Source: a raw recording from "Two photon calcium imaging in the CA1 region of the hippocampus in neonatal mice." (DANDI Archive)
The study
The authors image calcium in hippocampal area CA1 of unanaesthetised, head-fixed mouse pups 5 to 12 days old while recording spontaneous movements, to ask how activity of pyramidal cells and inhibitory interneurons relates to the pup's own movements and whether this changes with age.

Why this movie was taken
It is one of many recordings in the collection and was not chosen for what it shows, so it may be uneventful. Wild-type (SWISS) pup 190320_190325, postnatal day 5, spontaneous activity, no stimulus. Two-photon imaging (920 nm) of the CA1 pyramidal cell layer. GCaMP6s, from a virus injected into the ventricle at P0, is expressed in both pyramidal cells and interneurons; brightening reports calcium rises. No marker separates the cell types. One grey panel; 1 µm per pixel (nominal, enlarged 2x), field about 348 µm. The clip runs 0 to 59.48 s in 170 frames, each averaging 3 raw frames (about 0.35 s), so faster changes are blurred. Motion-corrected by the authors, edges trimmed, lightly smoothed, fixed contrast, gamma 0.8; no bleaching correction. Body movements can still shift the focal plane. Recorded events: twitches at 23.3, 44.0-45.5 and 52.7-54.4 s; unclassified movements at 7.9-10.8 and 31.3-33.9 s.

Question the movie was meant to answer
Which cells change in brightness during the minute, when, and is there any relation in time to the recorded movements?

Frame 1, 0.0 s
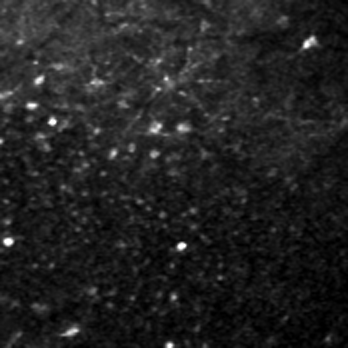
The tissue is CA1 of a five-day-old pup, where closely packed pyramidal cells, the future output of the hippocampus, are still wiring up with a sparser, mixed set of inhibitory interneurons. When such a neuron fires, calcium enters through voltage-gated channels and GCaMP6s brightens quickly, then fades over a second or more; in population imaging most single spikes escape notice [PMC8060029], while bursts stand out. In other work on neonatal rodents, twitches and startles are often followed by early sharp waves and firing in CA1, probably through sensory feedback [PMC10217913, PMC9762703], and GABA may still depolarise its targets. The recording asks whether these cells fire around the pup's own movements or independently of them.

At the start the pup has no recorded movement. Many small, round somata are faint, as expected of resting pyramidal cells, while scattered cells are bright. One frame cannot tell whether those are firing, still recovering from earlier firing, rich in indicator, or unhealthy with high resting calcium. The plane probably cuts obliquely, from soma-rich layer into a neighbouring dendritic layer, where diffuse neuropil glows and one cell sends out radiating processes. That cell and the bright multipolar ones nearby may be interneurons, but shape alone does not settle it.

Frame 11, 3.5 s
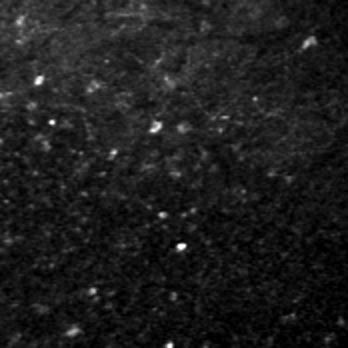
The network is recovering from activity that began before the recording. With no movement recorded, the cell at the far left edge loses nearly all its signal within about 2 s, a neuron in the upper left dims even sooner, and two small somata below the bright central pair fade too. The neuropil across the whole field dims by about 15% over the same 3.5 s, so the dendrites and axons of many unseen cells are probably clearing calcium as well. The radiating cell's processes fade with its soma, so some of their signal was probably dendritic calcium. These smooth declines suit calcium clearance and slow GCaMP6s decay after a shared burst whose onset we missed; slight focal drift may add to them.

A few other neurons rise at different moments: one near the upper left corner from about 1.8 s, then, by 2.8 s, an elongated soma below it and a small mid-field cell. This looks like sparse, staggered firing that needs no overt movement. Several bright somata barely change, so their brightness may reflect high indicator or resting calcium.

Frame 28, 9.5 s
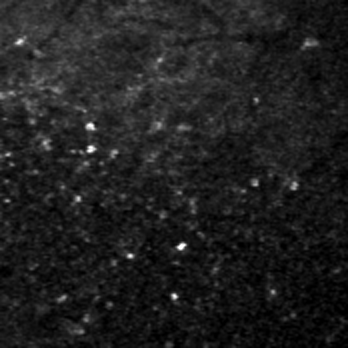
A scattered group of CA1 neurons becomes active together during the first recorded movement, after a period of quiet. From 3.5 to 8.4 s the network mostly winds down: the upper-left cells fade, and so does the brighter of the central pair, so its brightness was partly calcium and not just steady indicator, as I had suggested. The bright soma below it hardly changes and remains a candidate for high resting calcium or expression.

Movement begins at 7.9 s, yet at 8.4 s only one lower-left soma has clearly brightened. At 8.8 s a cell below the steady soma jumps to very bright, and by 9.5 s about ten others are up: two neighbours left of centre, several below, a pair on the right and one near the upper left corner. The neuropil rises with them over the whole field, by about a fifth between 8.4 and 9.5 s, so many more dendrites and axons are probably active than the bright somata show. Such a broad, fast rise suggests shared input, perhaps sensory feedback from the movement, though one event cannot prove a link. The tissue texture changes somewhat during the movement, so a focal shift may contribute, but the steady soma and upper-right cell stay in place, arguing against a large one.

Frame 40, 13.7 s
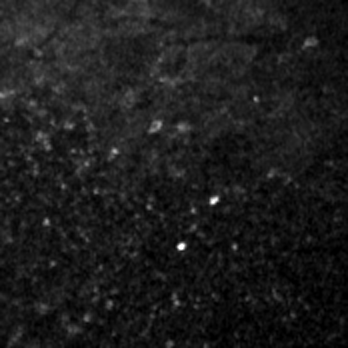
The movement-time burst spreads through more CA1 cells in sequence, then dies away once the pup is still. At 10.2 s, as several early responders dim, new somata light up: one near the lower left, one next to the steady soma and one just above it. By 10.9 s an elongated soma left of centre and a small mid-field cell join them. Diffuse neuropil also brightens, which probably reflects activity in many dendrites and axons. The cells are therefore recruited over a second or more, rather than in one synchronous volley.

Movement ends at 10.8 s, and from 11.6 to 13.0 s most cells fade as calcium clears and GCaMP6s decays. The two left-hand neighbours lose nearly all their signal. A ring-shaped cell, its indicator excluded from the nucleus, stays bright, through longer firing or a slight focus change. At 13.7 s one soma above the steady one flares alone, almost 3 s after movement, so sparse firing continues without it.

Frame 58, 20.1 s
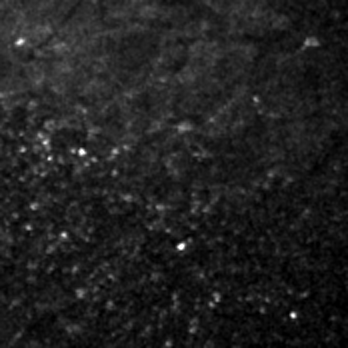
CA1 now produces a second scattered wave of activity with no recorded movement: the pup has been still since 10.8 s and the next twitch comes only at 23.3 s. First the earlier activity clears. The soma that flared alone fades over about 3 s, and the ring-shaped cell dims too, as expected for calcium removal and slow GCaMP6s decay. One lower-left soma rises modestly at 15.8 s, then a lower-right soma brightens strongly by 16.9 s.

From 17.9 s two adjacent left-side somata begin to rise. By 18.7 s one is very bright and the upper-left corner cell has joined it, and by 20.1 s many small somata are active on the left and below. Neuropil brightens across the whole field from 18.3 s and stands about 30% above its quiet level by 20.1 s, so the altered look of the upper field probably reflects dendritic and axonal calcium; the tissue shows no sign of a new plane shift. In spread, size and duration this wave matches the movement-time burst, which weakens the case that such bursts need movement; local recurrent or entorhinal input could drive it.

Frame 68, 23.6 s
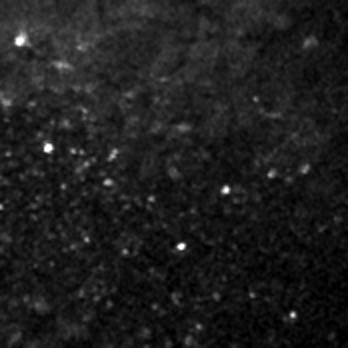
The second wave subsides and CA1 starts a new round of firing just before the twitch recorded at 23.3 s. From 20.8 to 22.5 s the brightest left-side soma and its neighbours fade as calcium clears. Recruitment continues meanwhile: a lower-left soma peaks near 20.8 s, and two cells at the left edge light up by 21.8 s.

By 22.9 s one left-side soma jumps from faint to very bright, the upper-left corner cell flares, and a cell right of centre begins to rise, becoming strong by 23.6 s alongside a pair on the right. Because the first rises precede the recorded twitch, feedback from it cannot easily explain them; an earlier undetected movement, shared drive to motor circuits and hippocampus, or coincidence remain possible. The later rises could include feedback. The upper-right cell blurs and a dark hollow on the left disappears by 23.6 s, so a focal shift may alter some of these late changes.

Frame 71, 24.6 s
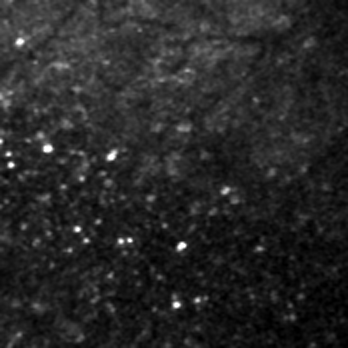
CA1 begins a much broader burst in the 1.3 s after the twitch, with somata joining in sequence while the neuropil brightens everywhere. By 23.9 s a soma left of centre jumps to near-maximal brightness and a lower-left cell rises, and by 24.6 s that lower-left cell is already dimming. Two adjacent small somata to its right begin at 24.3 s and are strong by 24.6 s, when cells at the left edge and a pair near the bottom also appear. From 24.3 s the neuropil of the whole field climbs steeply, by about a third between 23.9 and 24.6 s, which is best explained by calcium entering many dendrites and axons at once. This delay of about a second fits sensory feedback from the twitch, but the similar wave without movement and the rises before the twitch mean an ongoing network burst could explain it equally well.

The pup's movement does shift the plane slightly at 23.6–23.9 s. The right-hand pair loses much of its signal in that single step, quickly for GCaMP6s, so the rise I described there may have been partly a focus shift.

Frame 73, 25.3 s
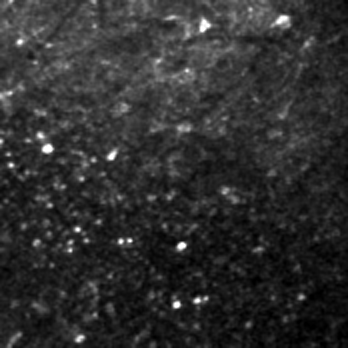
A strong, field-wide burst now sweeps CA1 about 2 s after the twitch, the largest response to a movement so far. Neuropil brightness nearly doubles from its quiet level by 25.3 s, in the soma-rich part as well as the upper dendritic part, and more cells start to rise around 25.0 s than at any earlier moment. A rise this smooth and widespread fits calcium entering many dendrites and axons together, so shared excitatory drive is likely.

Two multipolar cells along the top edge, distinct from the upper-right cell seen earlier, go from barely visible at 24.6 s to extremely bright by 25.3 s. They were faintly visible in the same places at the start, so they are more likely firing strongly than coming into focus, and may be interneurons recruited by the burst. Thin oblique processes below the upper-right cell also appear; some refocusing after the twitch may add to this. Further down, the changes are cell-specific. Two small left-edge somata and the lower-left cell dim as calcium clears, while the soma just above the brightest left-side cell, one near the bottom left and one at lower right brighten. The adjacent small pair and the brightest left-side soma hold steady.

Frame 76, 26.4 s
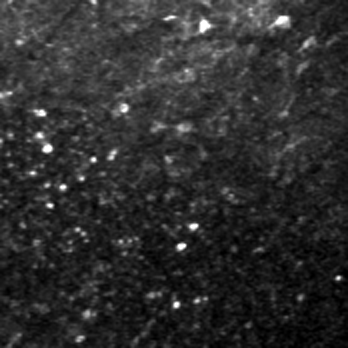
CA1's burst reaches its height 2–3 s after the twitch: neuropil across the field peaks near 25.7 s at about twice its quiet level and has only begun to fall by 26.4 s. New neurons keep joining while earlier participants drop out, so somatic activity is handed from cell to cell within this shared swell. By 25.7 s a ring-shaped cell in the upper left-centre jumps from faint to bright, and a small soma beside the elongated left-of-centre cell and another further down on the left rise with it. A soma near the left edge, one lower-left neighbour and a cell at the far right edge strengthen by 26.0–26.4 s, as does a soma just above the steady one.

Meanwhile the adjacent small pair, the elongated soma and the upper-left corner cell fade, consistent with calcium clearance. The two multipolar cells along the top stay at the display ceiling. Opposite changes in neighbours mostly reflect firing; fine processes on the right still sharpen, through calcium, slight residual drift or both. Such late recruitment is hard to explain by brief twitch feedback alone, and probably involves continuing network drive.

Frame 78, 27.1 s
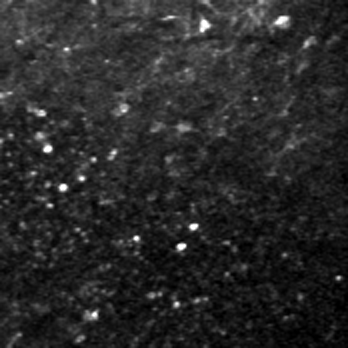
CA1's burst is subsiding almost 4 s after the twitch, with more cells clearing calcium than starting to fire. Neuropil brightness falls across the whole field, losing nearly a third of its rise between 26.4 and 27.1 s, as expected when the dendrites and axons of many cells clear calcium together. The ring-shaped cell that lit up at 25.7 s has lost much of its signal. A soma near the left edge, a small one beside the elongated cell, a lower-left neighbour and one near the bottom also dim, as expected once firing stops and GCaMP6s decays.

A few neurons still join. By 26.7 s one small soma in a faint cluster left of the steady soma jumps to bright while its immediate neighbours fade, and a small spot appears in the upper left; both are still present at 27.1 s. A lower-left soma strengthens, and a cell near the bottom left rises more gradually. Opposite changes in adjacent cells favour individual firing over tissue motion. With no new movement recorded, waning network drive probably explains this tail.

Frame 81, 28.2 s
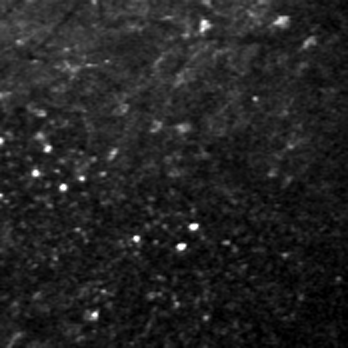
CA1's burst keeps waning almost 5 s after the twitch, and the neuropil continues to dim across the field, but single neurons still join while the pup is still. By 27.8 s one small left-side soma, between two already bright cells, jumps from faint to very bright and holds through 28.2 s, as GCaMP6s would after a brief burst of spikes. A cell at the left edge climbs over the same second, and another just below it appears at 28.2 s. Their bright neighbours change little, so local firing explains these rises better than motion.

Elsewhere calcium clears: the ring-shaped cell, the left pair above the brightest left-side soma, the far-right cell and several near the bottom fade. The small upper-left spot fades over the same second.

A dim cell with radiating processes emerges in the upper left from 27.5 s. Because the surrounding texture changes too and its soma stays dim, slight drift into its plane is probably more likely than strong firing.

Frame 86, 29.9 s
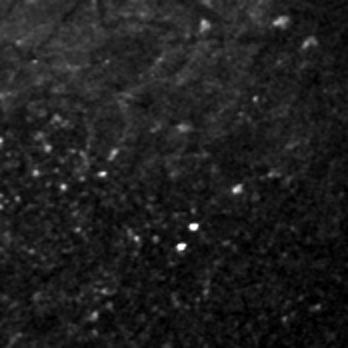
CA1's burst gives way to calcium clearance about 6 s after the twitch, with only a few neurons still starting to fire. The three brightest left-side somata fade steadily together from 28.5 s, including the one that lit up at 27.8 s, as do the soma left of the steady one and the bottom-left cell. A gradual decline over more than a second fits slow GCaMP6s decay after firing has stopped. The steady soma and its neighbour just above stay bright, though display saturation could hide modest dimming.

A small soma below the elongated cell jumps to bright at 28.5 s and holds for about a second before starting to fade, and two lower-left cells rise briefly. At 29.9 s a soma right of centre flares abruptly, 1.4 s before the next recorded movement, so feedback from that movement cannot cause it.

The upper-left radiating cell vanishes as thin processes appear nearby, which supports drift and could add slightly to the fading.

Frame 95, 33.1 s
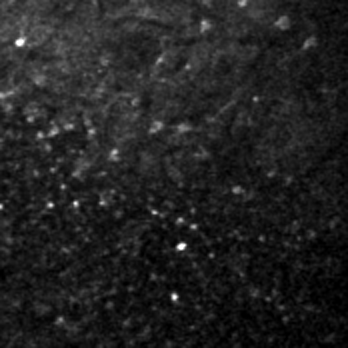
CA1 moves from a quiet tail into a new round of recruitment during the movement that begins at 31.3 s. Until 31.0 s calcium mostly clears: the brightest left-side somata keep fading, and the soma right of centre peaks near 30.3 s and then decays. The soma just above the steady one also dims markedly, so its brightness was largely calcium, while the steady soma hardly changes.

The first new rises, at the left edge and beside the elongated soma, appear by 31.7 s. A lower-left soma joins at 32.0 s, then the upper-left corner cell flares by 32.4 s together with the cell below the steady soma that also rose about a second into the first movement. By 33.1 s a cluster of left-side somata and a mid-field cell have brightened, and neuropil across the field has climbed about 25% since 32.0 s. Broad recruitment again lags movement onset by about 1.5 s, as in the first movement, which fits sensory feedback but not exclusively, given the wave without movement. Fresh oblique processes and softer upper-right cells suggest some plane shift, which could exaggerate the diffuse glow in places.

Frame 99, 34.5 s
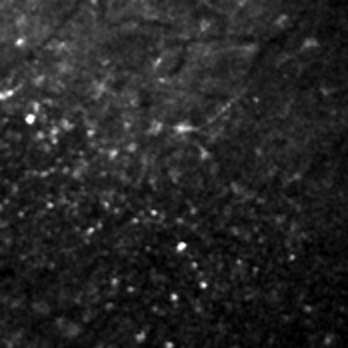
CA1 keeps passing activity between neurons as the movement ends at 33.9 s, with new firing beside cells that are already recovering. Neuropil across the field levels off near 34.1–34.5 s, about 50% above its quiet level, so the wave peaks just after the pup stops. By 33.4 s one left-side soma goes from faint to near-maximal brightness and stays there through 34.5 s, while the small soma just above it rises more modestly. Their still-dim neighbours argue for a local burst of spikes. Two small somata below the steady one join by 33.4–33.8 s, then a lower-left soma by 34.1 s and a few near the bottom by 34.5 s. Meanwhile two lower-left somata, the pair above the steady soma and the upper-left corner cell dim as calcium clears. Recruitment therefore outlasts the movement, which suits delayed feedback or self-sustained network activity equally well.

The mid-field multipolar cell brightens steadily over about 2 s, in step with the neuropil and with an oblique beaded process beside it, which favours calcium filling a cell and perhaps its dendrite. Softer top cells and dark gaps in the upper neuropil show that a plane shift probably contributes too.

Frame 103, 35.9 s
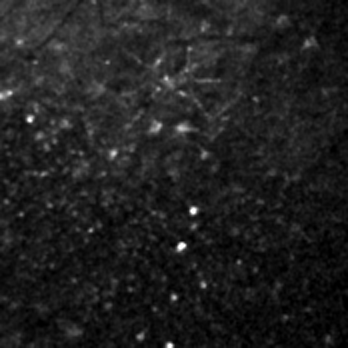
CA1's movement-time activity dies down about 2 s after the pup stops, as most of the recruited neurons clear calcium. The left-side soma that fired at 33.4 s fades steadily, as do its small neighbours and two somata below the steady one, while the steady soma and a bottom-edge cell stay bright. One small mid-field soma dims sharply by 34.8 s, quickly for GCaMP6s, so a plane shift probably adds to the decline. Against this trend, a soma above the steady one jumps from faint to near-maximal at 35.9 s. Its isolated rise suggests a local burst of spikes, like the lone flare at 13.7 s, and needs no ongoing movement.

A radiating cell emerges in the upper middle, its processes appearing from 34.8 s and sharpening by 35.9 s, while the beaded process fades and its soma stays modest. This suits slow drift better than firing. If it is the cell seen at 0 s, its early fading may also have been partly drift, not dendritic calcium.

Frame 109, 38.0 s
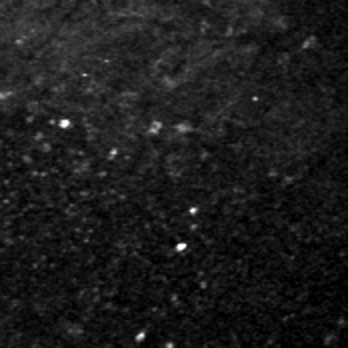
CA1 has largely returned to sparse firing 2–4 s after the movement ended, with most cells clearing calcium and only single neurons starting new bursts. The small left-side soma that had stayed bright fades into the background by about 37.0 s, and two small somata below the steady one dim as well. The soma above the steady one declines slowly after its flare at 35.9 s, as GCaMP6s does once firing stops.

At 37.7 s another left-side soma jumps from faint to near-maximal brightness within one frame and holds at 38.0 s. Its neighbours stay dim, so a local burst of spikes is likely, without any recorded movement nearby in time. A cell near the bottom also strengthens modestly while the bottom-edge cell beside it dims.

The radiating cell's processes fade from about 36.6 s, leaving a blurred soma by 38.0 s as the dark lines in the upper neuropil also disappear. This joint loss supports slow drift rather than falling calcium alone.

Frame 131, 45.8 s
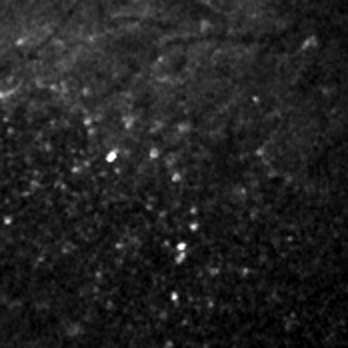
CA1 runs through about 5 s of clearance and sparse firing, then recruits a scattered group around the twitch at 44.0–45.5 s. Until 41.9 s the left-side soma that flared at 37.7 s decays into the background, and the flared soma above the steady one and the cells near the bottom fade, as expected when firing stops.

One cell breaks this quiet before the twitch: the soma between the flared and steady ones, already active at 26–31 s, rises slightly by 41.5 s and is very bright from 42.9 s, so feedback cannot explain it. At 44.3 s the elongated soma saturates at its lower end, with a short process glowing, probably a proximal dendrite filling with calcium; its rise is too close to twitch onset to order. The network follows: the cell below the steady soma that rose during two earlier movements lights up again by 45.0 s, neuropil begins to climb across the field at the same time, and by 45.8 s left-side, mid-field and lower somata are bright, including one touching the steady soma. This lag of about a second resembles the earlier movements and fits feedback or network spread. A curved process at the left edge and a radiating cell on the right suggest some plane shift.

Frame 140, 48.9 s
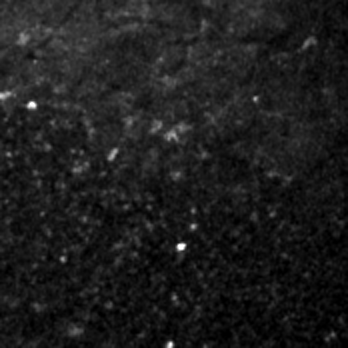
CA1's twitch-time activity subsides over the 3 s after the pup stops moving, with a few neurons still firing late. An irregular, multipolar soma above the elongated one jumps from faint to very bright by 46.5 s, and a broad bottom-left cell strengthens too, so recruitment outlasts the twitch by about a second. Both then fade. The elongated soma declines gradually, as expected from calcium clearance and slow GCaMP6s decay, while the soma touching the steady one, the left-edge cell and several mid-field and lower cells lose most of their signal. The steady soma hardly changes.

Isolated firing follows: the bottom-edge cell is bright by 47.9 s, and a left-side soma flares from background by 48.6 s, roughly 3 s after one twitch and 4 s before the next, so immediate feedback is unlikely. A mid-field cell's rise at 48.9 s is less certain. The right-hand radiating cell and its processes fade as a blurred upper-left cell appears, probably through some drift.

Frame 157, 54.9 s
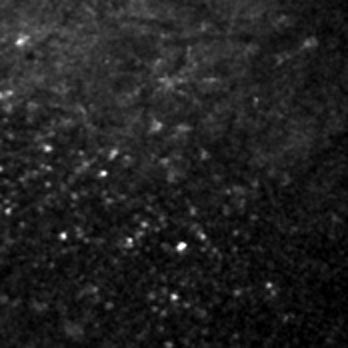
CA1 goes from isolated firing to another scattered wave of activity around the twitch at 52.7–54.4 s. First the earlier activity clears: the left-side soma that flared at 48.6 s decays over about 3 s, and the bottom-edge cell fades too. Single neurons still fire while the pup is still. A lower-right soma is bright at 50.0 s and one right of centre at 51.0 s, both with dim surroundings, then two lower-left cells rise by 52.1 s, too early for feedback from this twitch.

The cell below the steady soma, which also rose in three of the four earlier movements, is very bright again by 53.5 s, less than a second after twitch onset, and the soma below the elongated cell and the upper-left corner cell begin to rise with it. Neuropil brightens across the field from 53.8 s, left-side and lower neurons are joining by 54.2 s while the pup is still moving, and the wave is broadest near 54.9 s. This repeats the earlier lag of about 1–2 s and strengthens a temporal association, without proving feedback.

The upper-middle radiating cell and its processes reappear too, probably through movement-related focal shift, which could reveal some small somata.

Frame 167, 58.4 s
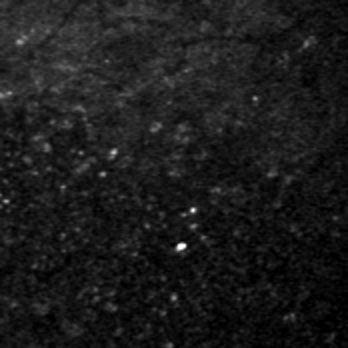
CA1's twitch-time wave dies away within about 4 s of the pup becoming still, while a few late cells extend it. One lower-left soma holds its brightness until 56.0 s and is nearly gone by 57.4 s; the lower-right cell, the upper-left corner cell and the soma below the steady one also fade, as expected when firing stops and calcium is cleared. A small group at the left edge and several cells near the bottom brighten by 55.6–56.0 s, then dim.

A soma above the steady one jumps from faint to near-maximal by 56.7 s, over 2 s after the twitch ended, and decays slowly. It is the cell that flared at 35.9 s, also about 2 s after a movement ended, so its bursts seem tied more to ongoing network activity or its own excitability than to immediate feedback. A small neighbour beside it becomes visible by 57.4 s.

The radiating cell gives way to oblique processes, so drift may add to some fading, but the steady soma remains bright.

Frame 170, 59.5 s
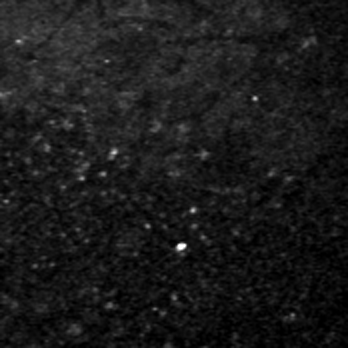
CA1 ends the minute near its quiet baseline, 4–5 s after the last twitch, with calcium clearing in most cells. The soma above the steady one keeps fading gradually, nearly 3 s after its flare, as slow GCaMP6s decay predicts, and its small neighbour is lost by 59.1 s. Only weak rises remain: a soma up and left of the steady one strengthens by 58.8 s and holds, and a small soma below the elongated cell emerges at 59.5 s, perhaps sparse firing. The upper-middle oblique processes vanish by 58.8 s, probably through drift.

Over the minute, broad recruitment recurred about 1–2 s after movements began, which fits delayed sensory feedback. Yet the wave near 20 s, the rises before twitches and the isolated flares show that CA1 also activates without recorded movement. The steady soma followed neither pattern, so high indicator or resting calcium remains likely, though saturation could hide changes.

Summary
CA1 pyramidal cells and interneurons fire in bursts. Calcium then enters and GCaMP6s brightens quickly, before fading over a second or more as calcium is cleared. In this P5 pup, a quiet background with sparse single-cell firing was broken by six waves, in which neuropil brightened across the whole field while small groups of somata joined and left over seconds. A seventh was already fading at 0 s.

Waves accompanied or followed the movements at 7.9–10.8 s, 23.3 s, 31.3–33.9 s, 44.0–45.5 s and 52.7–54.4 s. The one after the brief 23.3 s twitch was by far the largest, with neuropil about twice its quiet level at 25.7 s against 1.3–1.5 times in the others, so response size did not follow movement duration. Another wave, from 18.3 s, came without recorded movement and was as large as the first. Isolated cells also flared at rest, as at 13.7, 37.7 and 48.6 s. By 59.5 s CA1 was nearly quiet. The lag fits sensory feedback, though internal or entorhinal drive remains possible. Focal drift explains much of the radiating cells' appearance and loss, but not the waves.

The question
The movie answers partly. Many left-side, mid-field and lower somata change, in different combinations. Neuropil began to rise 0.5–1.4 s after each movement started and peaked 2–3 s after, and this alignment was closer than for any time-shifted version of the five movements, so a relation in time is well supported here. One cell below the steady soma rose within about 1 s of four of the five movements and not in the wave without movement. The relation is not exclusive: the 18–21 s wave had no recorded movement, some cells rose by 22.9 s, before the 23.3 s twitch, and one was very bright from 42.9 s, before the 44.0 s twitch. Another recording of this pup also showed rises after each of its five movements, whereas in a second P5 pup waves often came before or without them. Five movements, plane shifts and slow indicator kinetics prevent a causal claim. Cell types and effects of age cannot be judged from this single, unmarked recording.

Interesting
1. One soma above the steady cell flared at 35.9 and 56.7 s, 2–3 s after prolonged movements ended; the cells that flared at 13.7 s and stayed bright at 26–31 s are different neighbours. This could be a delayed or movement-offset response. Confidence is low; trace it, and the movement-linked cell below the steady soma, over many movements against shuffled times.

2. Waves passed between cells over seconds, with neighbours often behaving oppositely, inside a smooth field-wide neuropil swell. This may reflect immature assemblies or staggered somatic firing under shared input. Confidence is moderate for staggering, low for repeatable sequences. Test with faster, longer imaging and sequence analysis, then silencing of sensory or entorhinal input.

3. The steady soma stayed at the display ceiling in every frame, perhaps through high indicator, raised resting calcium or tonic interneuron firing. Confidence is high that it stayed bright, low about why, because changes above the ceiling are hidden. Test with unsaturated imaging, a calcium-independent reference, an interneuron marker and targeted recording.

